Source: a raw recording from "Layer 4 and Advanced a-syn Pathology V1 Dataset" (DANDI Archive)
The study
Alpha-synuclein preformed fibrils, which seed Lewy-like aggregates, were injected into mouse primary visual cortex (V1), and neuronal calcium was imaged there in vivo, in layer 4 at 3-6 months and, in Thy1-jRGECO1a mice, at an advanced stage 11-13 months after injection.

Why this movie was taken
It is one of many runs in the collection, a spontaneous activity run from live Thy1-jRGECO1a mouse 1222, 12 months after injection; no stimulus is listed. The file does not say whether this mouse got fibrils or was a control. Two-photon imaging of jRGECO1a, a red calcium indicator in excitatory neurons that brightens when they fire; it does not label aggregates. Left: fluorescence, fixed contrast. Right: same field, dF/F above each pixel's 30th percentile in this clip, black 0% to white +32%; fine speckle is noise and embossed edges are tissue motion. The clip is an excerpt (raw frames 1023-1622 of 3000, 10 per s), 4 raw frames averaged per movie frame, 150 frames over 0-59.6 s, rigidly aligned and smoothed in time and space, so brief events are blurred. Bleaching is not corrected. Scale not recorded; view may be rotated or mirrored.

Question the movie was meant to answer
What spontaneous calcium activity, if any, do neurons in this V1 field show, where and when?

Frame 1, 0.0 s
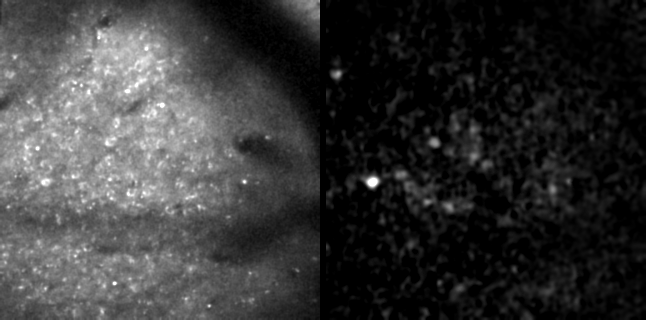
This field is living mouse V1, where excitatory neurons expressing jRGECO1a sit in a felt of their own dendrites and axons (neuropil). Action potentials open voltage-gated calcium channels, calcium binds the indicator, and the cell brightens quickly. It fades as calcium is pumped out: in V1 of Thy1-jRGECO1a mice the half-decay is only about 0.11-0.18 s (PMC6181368), so a signal lasting seconds implies continued spiking. Many small somata stand out from the neuropil, some as rings, as expected for an indicator carrying a nuclear export signal. The dark bands and oval gaps are probably blood vessels or their shadows, where neurons cannot be read. Without a stimulus, firing here should reflect recurrent cortical and thalamic input and the animal's behavioural state. The study asks whether advanced alpha-synuclein pathology alters such activity, but this mouse's treatment is unknown and aggregates are unlabelled, so this clip alone cannot test that.

At the start the network is mostly quiet, with sparse activity. One neuron on the left is strongly above its baseline, its compact signal coinciding with a bright soma, so it has probably just fired a burst. Two other soma-sized spots, also over labelled cells, are moderately raised. Fainter patches to the right of the brightest cell may be weak neuropil or out-of-focus activity. Whether these signals are transients depends on how they decay.

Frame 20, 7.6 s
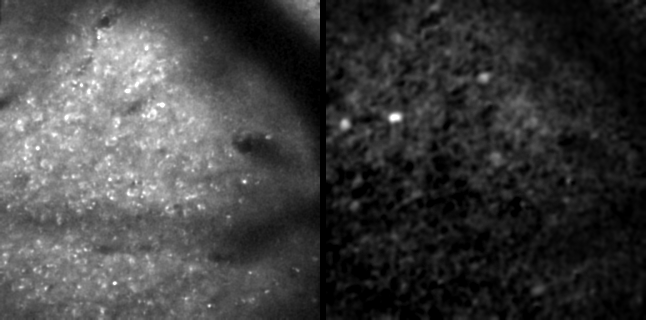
Different neurons take turns firing, so activity stays sparse and asynchronous at the level of somata. The cell that was strongest at the start had fallen to near baseline by 1.2 s, which supports the earlier reading that it was fading after a burst. Its decay fits calcium being cleared from the cell once firing stopped.

Other soma-sized signals then come and go at new positions. About ten scattered cells are raised at 1.2 s, the field is nearly silent at 2.4 s, and a lower-left cell leads another small set at 3.2-3.6 s. By 5.2 s one upper neuron and one near the left edge are strongly raised and a third, right of centre, moderately so after rising gradually from 2.4 s; all are fading about a second later. Now two different neurons on the left have brightened, with an upper one weaker. This turnover suggests brief bursts in individual cells rather than a spreading wave.

A faint, diffuse rise accompanies the cells at 1.2 s, when it is about 4% in the well-labelled tissue but only 1% in the poorly labelled tissue, and again now, when both gain about 5%. The tissue barely shifts in between, and compact bright spots keep their contrast, whereas a change in overall brightness would have scaled them too. Shared neuropil input is therefore the likelier source, perhaps linked to the animal's state.

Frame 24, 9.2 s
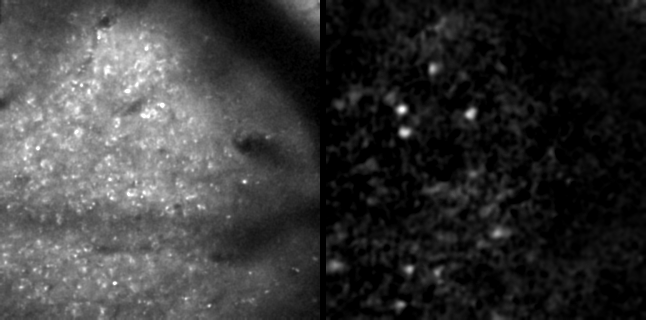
The active set of cells switches almost completely, and this time several neurons brighten nearly together. The two strong left-hand neurons hold their signal to 8.0 s, are weak at 8.4 s and near baseline by 8.8 s. As they fade, a scattered group begins to rise, including a close pair on the left, an upper cell and several in the lower tissue beyond the dark band. Most are strong by 8.8 s, while a neuron to the right of the pair peaks later, at 9.2 s. Distant cells rise together with no travelling front, which would fit shared recurrent or state-linked input, while the diffuse upper signal is lower by the end than at the start.

The loss of the first pair over two movie frames is no faster than calcium clearance allows, since in V1 of Thy1-jRGECO1a mice the signal halves in about 0.11-0.18 s (PMC6181368). A small shift in focal depth could also swap which somata are in focus. However, persistent bright spots smaller than a soma, which should be more sensitive to focus, keep the same contrast throughout. Bursts that stop in some cells and start in others remain the better reading.

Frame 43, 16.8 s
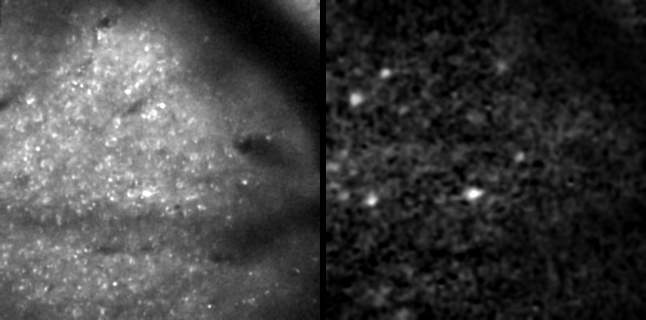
Sparse firing continues, with near-silent spells between small groups of active neurons. The cells raised at 9.2 s dim together and the field is almost silent at 10.0-10.4 s, as expected once firing stops and calcium clears. A new group then fires around 11.2 s, led by a lower-left cell with others in the upper tissue and near the dark band.

The neuron near the upper left edge is good evidence for firing. It is among the strongest signals so far from 12.4 to 13.2 s, its soma stands out in the raw fluorescence, and it is still moderately raised at 14.4 s. That is longer than clearance alone should take with this indicator, so it probably kept spiking. The streaked signals lower in the tissue at 12.8 s may be partly motion, because the tissue jumps by about half a pixel then. At 13.6-14.0 s a left-hand neuron fires strongly just above the dark band, and has gone by 14.8 s.

After a quieter 15.6 s, a different set brightens at 16.8 s: two upper-left neurons, one lower left and one just above the dark band. The last was also active at 13.6-14.0 s, so some cells probably fire repeatedly. A faint rise also spreads across the field, including poorly labelled tissue; shared neuropil input could produce it, perhaps linked to state.

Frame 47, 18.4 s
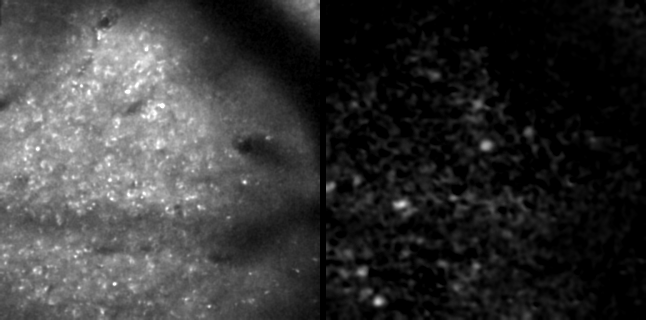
A second small group of neurons takes over as the first fades, and their staggered time courses fit separate bursts better than one focal shift. The two upper-left cells dim stepwise from 16.8 to 18.0 s, more slowly than calcium should clear in these mice, so their firing probably tapers off. The neuron just above the dark band holds its signal through 17.2 s, eases at 17.6 s and is weak by 18.0 s, when its soma also stands out less in the raw fluorescence.

Meanwhile a cell left of it near the band, one in the mid-upper tissue and one at the lower left rise by 17.6 s, stay strong at 18.0 s and are fading at 18.4 s. These distant cells rise within about 0.4 s with no visible front, so shared input is possible, though not shown.

The diffuse signal, which had risen about 5-7% across labelled and poorly labelled tissue by 17.6 s, collapses by 18.4 s. Compact bright spots do not brighten with it, so overall brightness cannot explain it. Neuropil shared across the field is a plausible source: in other V1 imaging, neuropil fluctuates coherently over at least 200 µm (PMC5519560).

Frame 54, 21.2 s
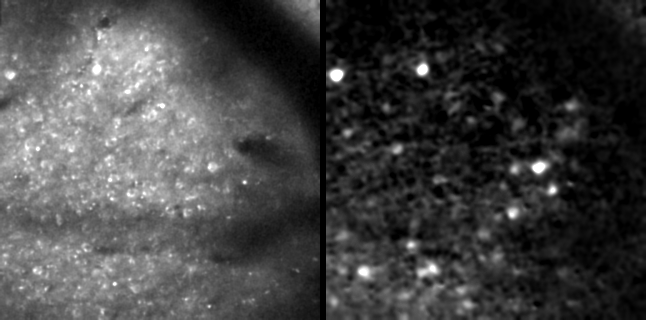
The network goes from near silence to its broadest coordinated burst so far. The earlier group fades, and only a few neurons remain raised at 20.0-20.4 s. By 20.8 s, two upper-left neurons, a cluster to the right and several cells below the dark band have brightened together, and most strengthen by 21.2 s. Two upper cells and one on the right now also stand out in raw fluorescence while their neighbours look much the same, which favours calcium influx from firing over a focal shift.

The diffuse rise is regional: by 21.2 s it is near 10% below the dark band but under 3% in the upper tissue, so overall brightness cannot explain it. It is strongest where many of the lower somata fire, as expected if neuropil there shares the input. Near-simultaneous onset with no visible front suggests shared recurrent or state-linked input, though frame averaging could hide rapid spread.

Below the band, the strong lower-left neuron was active at 19.2 s, weak at 20.0 s, and is strong again now. Its companions differ, however: the cells to its right that were raised at 18.8-19.6 s stay quiet now, and the ones now active were quiet then. One neuron can therefore join different groups.

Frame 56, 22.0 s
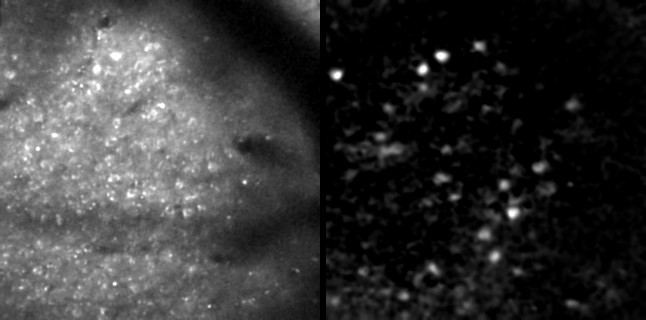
The coordinated burst reaches its widest extent at 21.6 s and then breaks up into staggered activity, with later neurons joining while earlier ones fade. Of the two upper-left neurons, the edge cell dims to about half its peak by 22.0 s but remains strong, and the other barely changes. The brightest right-hand cell and the lower-left neuron lose most of their signal by 22.0 s, as expected if calcium is being cleared after firing stops. Over the same 0.8 s, a neuron beside the upper cell rises in two steps and now stands out in raw fluorescence. Another upper cell follows, as do several in and around the dark band below the right-hand cluster.

These cells brighten while the diffuse signal falls across most of the field, so a general brightness change cannot explain them, and their opposite courses favour firing over a uniform focal shift. The later cells near the band might suggest local spread from the cluster, but late onsets in the distant upper tissue argue against a single wave. Recurrent excitation could prolong the burst, though separate inputs would look similar.

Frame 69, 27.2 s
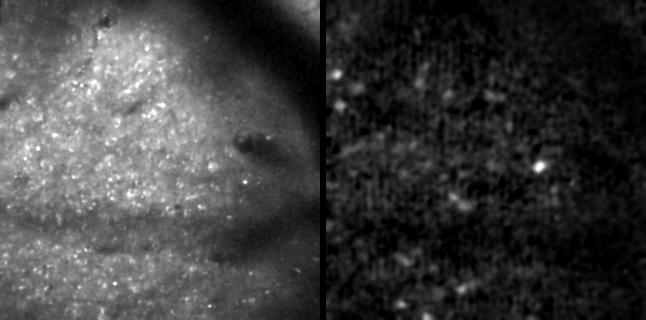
The coordinated burst ends without a field-wide restart, and the network returns to sparse firing by individual cells. One of the two strong upper neurons has dimmed by 22.8 s while its partner stays bright until then; both are weak by 23.6 s. A cell just below them peaks as they fade, a neuron above the left part of the dark band fires at 23.2-23.6 s, and a cell appears at the lower-left edge, so the burst ends raggedly before near-silence at 24.4 s.

The neuron at the upper-left edge dims to a weak signal by 24.0-24.4 s, then climbs to a strong one at 25.2-26.4 s. This regrowth while most cells are quiet points to renewed firing, not slow clearance alone. The right-hand neuron, moderately raised at 22.0 s and near baseline at 24.8-25.6 s, is strong at 26.4 s and now the brightest. Cells active in the burst can therefore fire again without most of their earlier partners, so any coupling is probably loose.

The faint field-wide rise now is striped, so it probably reflects imaging or motion more than neuropil.

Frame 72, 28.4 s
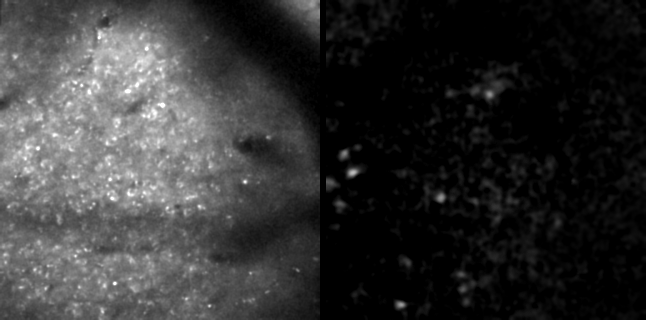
Firing passes to another small set of neurons with staggered timing, so the network stays sparse and does not rebuild the earlier burst. The right-hand neuron loses about half its signal by 27.6 s and is near baseline by 28.0 s, when its soma also stands out less in raw fluorescence, as expected if calcium is cleared after firing stops. The upper-left edge cell fades too, but the one below it peaks at 27.6 s before dimming.

An upper neuron, already strong at 27.6 s, peaks at 28.0 s and then weakens. Two close neurons on the left start weakly at 27.6 s, strengthen by 28.0 s and still hold now, while the diffuse signal collapses around them, so overall brightness cannot explain them. Near the dark band, one cell fades as its immediate neighbour rises. That could be local recruitment or separate input.

The vessel gap's outline varies a little over this step, but the tissue hardly shifts and compact bright spots keep their contrast. Several exchanges also began earlier, so these handovers are better explained by firing than by focus.

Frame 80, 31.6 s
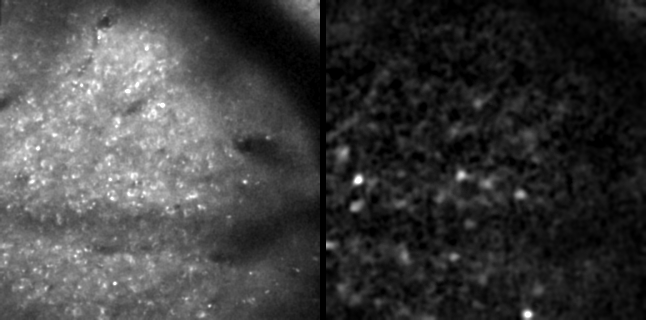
The network keeps firing sparsely, with small groups overlapping rather than joining one burst. The left-hand pair fades by 28.8 s and is near baseline at 29.6 s, as expected if calcium is cleared after firing stops.

Two nearby neurons above the dark band then follow opposite courses. The upper one peaks at 30.0 s, drops at 30.4 s, and is strong again from 31.2 s until now, so it probably fires a second burst. The lower one, active earlier, weakens at 29.6 s, regains strength at 30.4 s and then fades. These exchanges between close cells favour separate firing over a uniform focal shift.

On the left, an immediate neighbour of the earlier pair is very strong by 31.2 s. It is now joined by a cell below it, the upper cell of that pair, one on the right and one at the lower edge. The distant partners could reflect shared input. The diffuse rises at 30.0 s and now reach poorly labelled tissue, but the field stays still and compact bright spots keep their contrast, so shared neuropil input is a better explanation than motion or focus.

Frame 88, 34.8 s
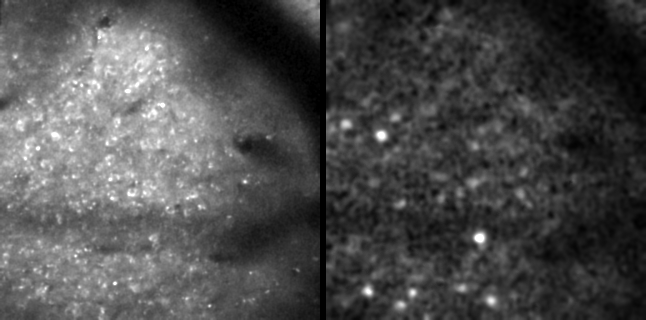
Activity dwindles to a few cells without stopping, then a new scattered group fires almost together. The left-hand pair and the right-hand neuron are dimming or holding at 32.0 s, and by 32.8 s the pair is near baseline, as expected once calcium is cleared.

A neuron near the left edge then becomes the strongest cell at 32.8-33.2 s. It fades by 34.0 s but is strong again by 34.8 s, which probably marks renewed firing. A cell at the lower edge is also raised through 33.6 s, and at 34.0 s two neurons in the upper tissue brighten together and then fade.

By 34.4 s, a left-hand cell and one within the dark band are very strong, with weaker cells along the lower tissue. Most of these hold or strengthen at 34.8 s, and the left-hand soma now stands out in raw fluorescence. Their spread-out, near-simultaneous onset would fit shared input. A diffuse rise of 7-9% accompanies them in labelled and poorly labelled tissue alike. Compact bright spots do not gain contrast with it, as a brightness change would require, nor lose it, as a focal shift would. Widespread neuropil activity is therefore a reasonable reading.

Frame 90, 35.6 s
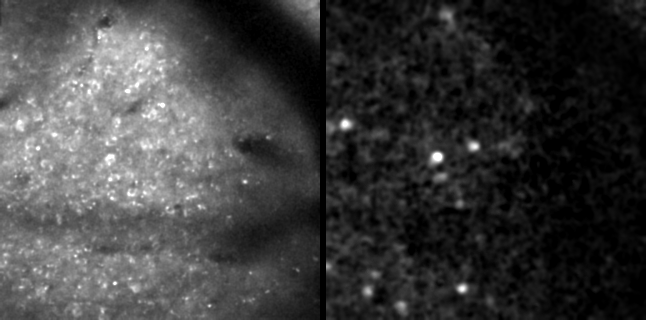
Firing passes to a new trio of neurons as the previous leaders fall silent. The very strong left-hand cell and the one within the dark band both dim by 35.2 s and are near baseline now, as expected if calcium is cleared after firing stops. The left-hand soma also stands out less in raw fluorescence. Meanwhile, the left-edge neuron strengthens at 35.2 s and stays strong, confirming its renewed firing.

In the middle tissue, one neuron is strong by 35.2 s and then eases slightly, while its neighbour to the left rises in two steps to become the brightest, its soma now prominent in raw fluorescence. This stagger could reflect local recruitment or separate inputs.

The diffuse signal collapses after 35.2 s, but compact bright spots keep their contrast, so the late losses need no change of focus and fit the end of firing together with falling neuropil activity. In the lower tissue, one neuron strengthens and two persist more weakly against that fall, as expected if those cells are still firing.

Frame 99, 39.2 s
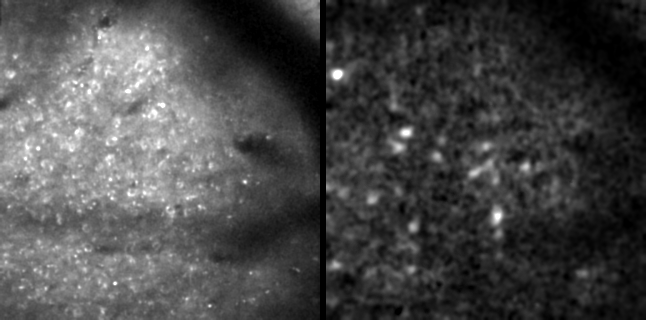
Firing passes from the middle-tissue trio to a broad scattered group, out of which one neuron at the upper-left edge stays active longest. By 36.0 s the trio's leader still shines while its two partners have nearly vanished along with the diffuse signal; it drops by 36.4 s but stays weakly to moderately raised to 39.2 s. At 36.8-37.6 s about a dozen or more cells are raised, including a very strong pair lower in the middle tissue, a left-edge neuron and one below the left part of the dark band. The strong middle pair fades by 38.0 s.

The upper-left edge neuron is moderate at 36.8 s, strong by 37.2 s and still very strong now, and its soma now stands out in raw fluorescence. Holding this level while the background falls and rises suggests sustained or repeated firing. A left-edge neuron below it dims by 38.4 s, whereas a lower-left cell stays strong until then and is weak now.

Two close left-hand neurons and one near the dark band now join, perhaps through shared input. The streaked middle signals could be neurites, because the tissue is almost still, and the diffuse rise around them probably includes neuropil.

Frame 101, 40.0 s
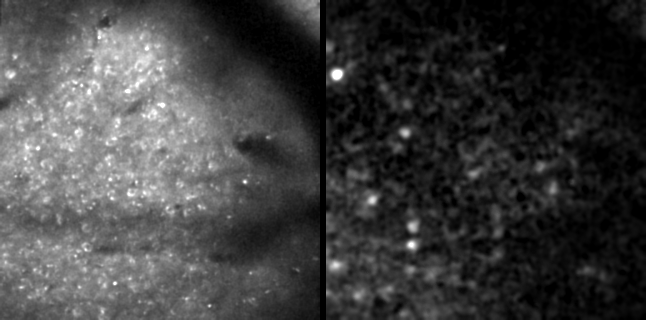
Activity shifts from the middle tissue to a left-hand and lower-left group, while the upper-left edge neuron keeps firing. That cell has stayed strong since 37.2 s, longer than most transients here, and its soma still stands out in raw fluorescence, so repeated spiking is more likely than one slowly clearing burst.

The strong cell near the dark band begins to dim by 39.6 s and is weak now, as expected once calcium is cleared. At 39.6 s a left-hand neuron rises from moderate to very strong, and one below it strengthens; both then ease slightly. A third, just beneath that one, is moderate at 39.6 s and very strong now, despite the diffuse signal collapsing across the upper and right tissue. It had also fired at 37.2 s, so it is active twice within three seconds. This favours firing over a brightness change; the stepwise order could reflect local recruitment or separate inputs.

Of the streaked middle signals, one short segment outlasts the rest and fades gradually, so it is probably a cell or neurite rather than purely motion. The upper cell of the left pair declines together with the diffuse signal, perhaps because both lose a common input.

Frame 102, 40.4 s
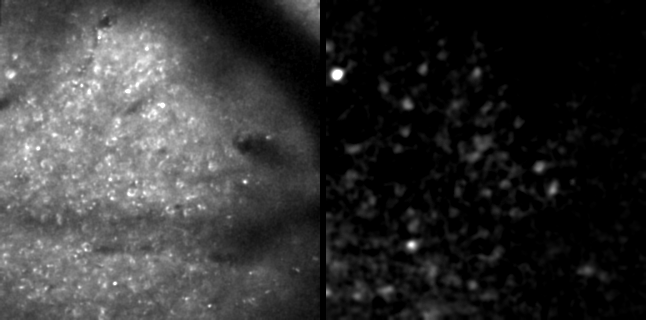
The left-hand and lower-left group falls apart, leaving two neurons still strongly active: the upper-left edge cell and the lowest of the left-hand trio. That lowest cell was the last of the three to rise and now holds nearly its full signal, while its immediate upper neighbour and the first cell drop close to background, as does the neuron at the lower-left edge. Staggered bursts that end at different times would produce this, with calcium cleared first from the cells that stopped firing earlier.

Losing more than half the signal in 0.4 s is within what clearance allows in these mice, where half-decay takes only about 0.11-0.18 s (PMC6181368). The diffuse signal falls further around these cells while compact bright spots keep their contrast, so neuropil activity probably drops too. Two close neurons below the right-hand vessel gap hold or strengthen slightly against that falling background, and a few upper cells become weakly to moderately raised. These probably reflect modest firing, but the upper signals need to persist to be convincing.

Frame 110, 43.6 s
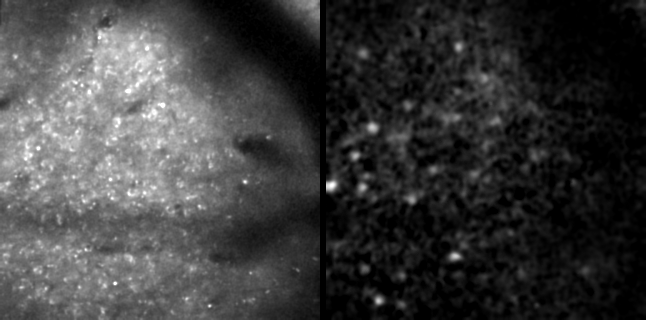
The long-firing upper-left edge neuron finally falls quiet, and the network passes through near-silence before a different scattered group becomes active. That neuron is still very strong at 40.8 s, weak by 41.6 s and faint to 42.4 s, and its soma no longer stands out in raw fluorescence. This tail is longer than simple clearance with this indicator, so slow removal of calcium after sustained spiking, or a few late spikes, probably prolongs it. The last cell of the left-hand trio is already weak by 40.8 s.

Most of the weak upper signals do not persist, but two upper neurons rise together to a peak at 41.2 s; the right-hand one is weak by 42.0 s, while the other fades more slowly to 42.4 s. These two probably fired.

By 42.8-43.2 s new cells are active, including one just above the dark band that then weakens. Now a left-edge neuron is the brightest, while left-hand and lower cells strengthen. Their mixed courses favour separate firing. The accompanying diffuse rise is about twice as large in labelled as in poorly labelled tissue, so it probably includes neuropil activity.

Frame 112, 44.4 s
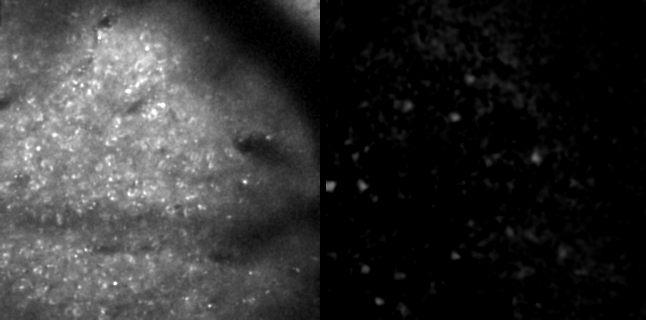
The scattered group breaks up, and the neurons in it fall quiet in a staggered order. By 44.0 s one strong left-hand neuron and two upper cells have lost part of their signal, as expected if calcium is being cleared after their firing stopped. Over the same step, the left-edge neuron and a left-hand cell beside it stay strong. A mid-upper neuron becomes more distinct, and a cell to the right, toward the vessel gap, rises from faint to moderate. These opposite courses, under a slightly falling background, favour separate firing over a shared brightness change.

By 44.4 s almost every cell has dimmed together, including the lower-tissue neurons that were still strong 0.4 s earlier. The diffuse signal disappears around them but persists faintly in poorly labelled tissue at the lower right. The cells lose about half their signal, no more than clearance allows, and compact bright spots keep their contrast, so focus need not be involved. Near-synchronous withdrawal of a shared input is plausible, although part of each cell's drop is the surrounding neuropil fading. The mid-upper neurons and the left-edge pair remain visible above the dark background, probably with calcium still elevated.

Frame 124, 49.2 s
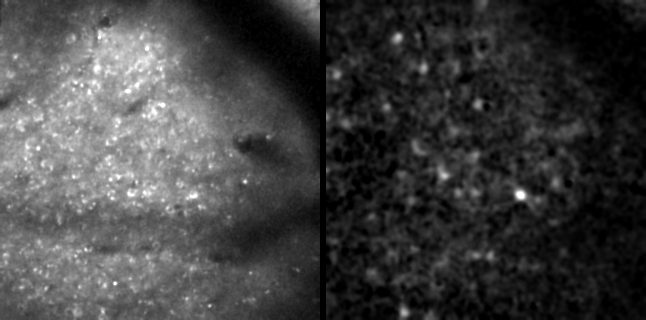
Firing passes from a persistent lower-left pair to the upper-left edge, then to the tissue just above the dark band. The lower-left neurons, dimmed at 44.4 s, are strong again by 45.2 s and stay raised through 46.8 s; one is still raised at 48.0 s. The left-hand cell also recovers, staying strong at 46.0-46.8 s before vanishing. Their separate return times point to renewed firing in each cell.

A neuron at the upper-left edge, apparently the long-firing cell, brightens almost alone by 47.6 s, stays very strong at 48.4 s and is weak to moderate now. Rising amid a quiet background favours firing, followed by calcium clearance.

Two neighbours above the band are faint at 47.6 s, strong at 48.4 s and weak now. As they fade, a cell to their right becomes the brightest, its soma standing out in raw fluorescence. That could be local recruitment or separate input. Several upper cells join, and a field-wide rise of about 4% accompanies them. Compact bright spots do not brighten with it, so it probably includes neuropil activity.

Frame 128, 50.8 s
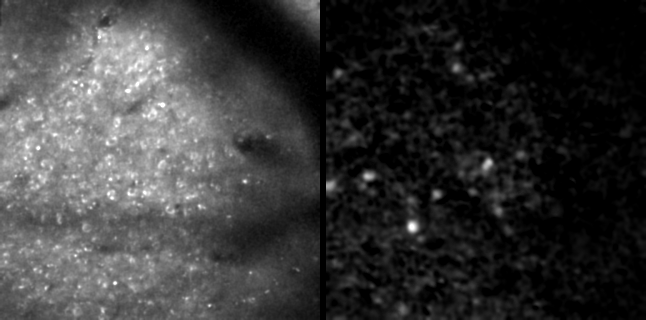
Firing moves from the tissue just above the right part of the dark band to a small left-hand group, as the earlier cells fall quiet. The brightest neuron is still strong at 49.6 s, then only a faint patch at 50.0 s, and its soma no longer stands out in raw fluorescence. Calcium clearance would produce this, since the indicator's signal halves in well under 0.4 s in these mice (PMC6181368). A companion upper cell drops in the same step, so the two may have lost a common input.

On the left, a neuron above the band brightens at 49.6 s, holds at 50.0 s and then fades. The cell just below it, inside the band, is faint at 50.0 s, strong by 50.4 s and now the brightest. This could be local recruitment or separate input. A left-hand cell also becomes strong by 50.4 s and holds, with another at the left edge. They brighten as the diffuse signal falls, which favours firing over a brightness change. Middle and upper cells are only now joining, so their transients are less certain.

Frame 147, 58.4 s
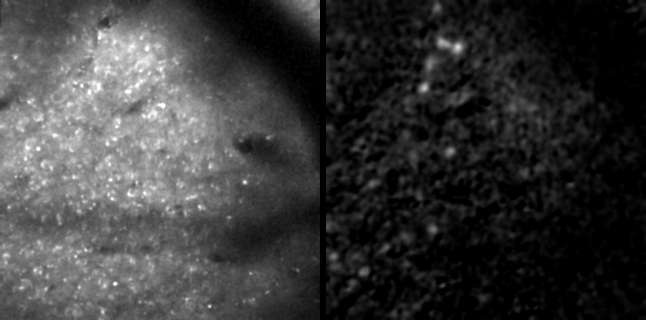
The network drops to near silence, then fires sparsely again in shifting small groups. By 52.0 s almost no cell is active and the diffuse signal is at its lowest, while compact bright spots keep their contrast, so somata and neuropil probably fall quiet together.

A neuron right of centre fires two separate bursts: it is strong at 53.2-54.0 s, back near baseline at 54.8-55.6 s, and strong again at 56.4-56.8 s. A lower-tissue pair is raised at 53.2-54.4 s. Between the two bursts other cells take over, including a lower-left neuron at 54.8 s and a left-hand and a lower-edge neuron at 55.6 s, while a cell nearer the vessel gap peaks at 56.0 s.

The upper-left edge neuron, apparently the repeatedly active one, also fires twice. It is moderately strong near 54.0 s, weak at 55.2-55.6 s and very strong at 56.4-57.2 s, when a neighbour above it joins. Their close pairing could reflect local coupling or shared input. Both are near baseline now, as expected once calcium clears.

Several upper cells now brighten together, but the tissue moved by almost a pixel around 57 s and the field is still streaked, so shared firing there is uncertain.

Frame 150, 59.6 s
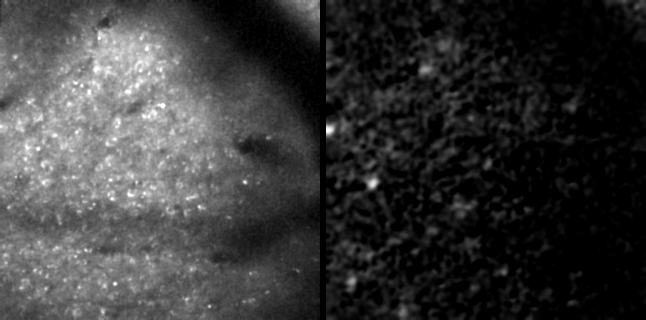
Firing passes from the upper tissue to two left-hand neurons, so the clip ends as it ran: sparse, with small groups taking turns. The close upper pair dims from 58.4 to 59.2 s, and the cell below them fades over the same time, as expected if calcium is cleared after firing. The neuron between them instead becomes more distinct and is strengthening now. These opposite courses make firing likelier in the upper group than the earlier motion concern allowed.

A left-edge cell jumps to very strong at 59.2 s and holds as the strongest signal. A left-hand neuron climbs from faint at 58.4 s to strong now; it lies where the brightest cell of the first frame was, so one neuron probably fires at both ends of the clip. Both stand out as the diffuse signal falls, which favours separate bursts, although the edge cell sits where motion is hardest to exclude. A mid-field neuron, raised through 59.2 s, halves with the background, which clearance can explain. A short linked streak at 59.2 s could be neurites or two cells. The latest bursts are cut off before their decay can be seen.

